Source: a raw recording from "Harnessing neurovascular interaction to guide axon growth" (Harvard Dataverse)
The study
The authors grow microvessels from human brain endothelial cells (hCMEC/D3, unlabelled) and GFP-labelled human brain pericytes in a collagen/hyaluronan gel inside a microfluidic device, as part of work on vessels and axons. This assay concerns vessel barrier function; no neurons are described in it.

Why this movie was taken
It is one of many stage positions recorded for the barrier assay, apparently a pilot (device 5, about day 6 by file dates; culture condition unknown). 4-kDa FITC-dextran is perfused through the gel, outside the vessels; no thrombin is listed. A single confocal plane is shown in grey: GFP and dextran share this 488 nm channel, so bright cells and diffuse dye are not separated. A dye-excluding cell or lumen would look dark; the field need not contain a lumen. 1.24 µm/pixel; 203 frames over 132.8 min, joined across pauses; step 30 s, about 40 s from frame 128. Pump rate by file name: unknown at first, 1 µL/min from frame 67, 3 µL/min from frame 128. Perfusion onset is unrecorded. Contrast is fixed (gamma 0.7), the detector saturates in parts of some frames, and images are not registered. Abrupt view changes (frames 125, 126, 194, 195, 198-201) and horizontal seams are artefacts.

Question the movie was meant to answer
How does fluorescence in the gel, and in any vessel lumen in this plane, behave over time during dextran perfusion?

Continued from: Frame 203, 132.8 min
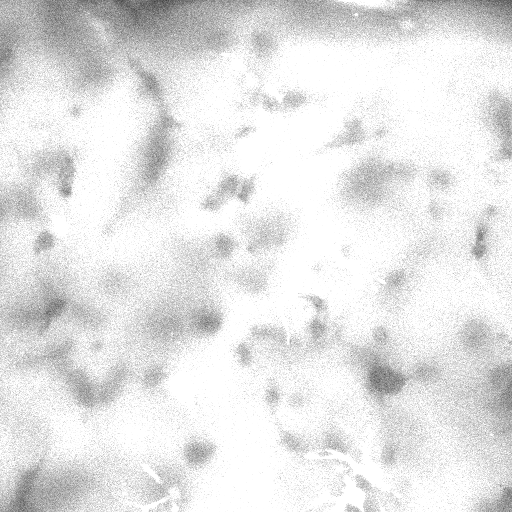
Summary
The gel models the brain microvessel wall: unlabelled endothelial cells can form tubes, and GFP-labelled pericytes live in the matrix around them. Dextran added outside tests the barrier, because intact cells and tightly sealed lumens should stay dark while the gel fills.

The matrix was almost dark for about 8 minutes, so the early signal was pericyte GFP. Dextran haze appeared by about 11 minutes, strongest on one side, and spread across the field. From about 20 minutes it outlined dye-excluding objects, probably endothelial cells or vessel pieces. Loading then continued without a break to 117.7 minutes, slowing on the near side while the far side caught up, with no obvious response to the listed pump changes. The steps at 43.4 and 83.5 minutes are recording pauses of about 5 and 9 minutes, during which dye kept arriving. A surge roughly ten times faster began abruptly at about 118 minutes. The near side levelled off by about 124 minutes and the far side a few minutes later. The gel remained heavily loaded to 132.8 minutes, about a third of the field saturated. Pericytes visible above the dye kept their main arms; the central ones were eventually masked, and one partner of the touching pair left the plane, probably by focus drift. Frames such as 129.5 minutes show probably another depth of the same region, not clearance; the gel there had also brightened more than twofold since 81.5 minutes.

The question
The movie answers the question partly. For the gel, the answer is clear in outline: fluorescence is nearly absent at 0 minutes, higher at 60.5 and 100.6 minutes, and very high after the surge. The side-to-side slope shrinks steadily and is gone by the end, while the top margin stays dimmer. Saturation hides the true final level in the centre.

For a vessel lumen, the movie gives no answer. The compact body above the lower branched pericyte excludes dye at 60.5, 100.6 and 132.8 minutes, and from 83.5 minutes to the end, surge included, it keeps about half the signal of the gel around it. It and the slit pale only in proportion to the gel, so they are not filling. Monolayers of this cell line pass 4-kDa dextran fast enough [PMC3623852] that an ordinary tube should fill within minutes, so solid cells or clusters are the likelier reading. No wall around a lumen is resolved, so neither leakage nor tightness is shown.

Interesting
1. Dye-excluding streaks and small bodies lie beside pericyte arms, notably at the upper pericyte's tips (100.6 minutes). They could be early pericyte-endothelial contacts; in other collagen gels pericytes are recruited to assembling endothelial tubes [PMC11219904]. Confidence is low, because overlap in depth is possible. Confocal stacks with endothelial CD31 and basement-membrane staining would test this.

2. Many excluders are compact or short, with only a few chain-like or V-shaped ones (132.8 minutes). Endothelial cells may still be assembling, or the plane may cut longer vessels across. Confidence is high that the objects exclude dye without filling, and low on their identity. Labelled endothelial cells imaged in three dimensions over several days would decide between them.

3. Loading jumped at about 118 minutes, the far side lagged, and the near side levelled off first. Another position in the same device surged at the same moment, while a third rose only minutes later, so the cause probably lies in dye or flow delivery to the device rather than in this patch of matrix or in the detector. Confidence is high that the signal rose unevenly and moderate on an upstream cause. Logged inlet concentration and pressure, tracer beads and photobleaching recovery, with cell-free gels as controls, would test this.

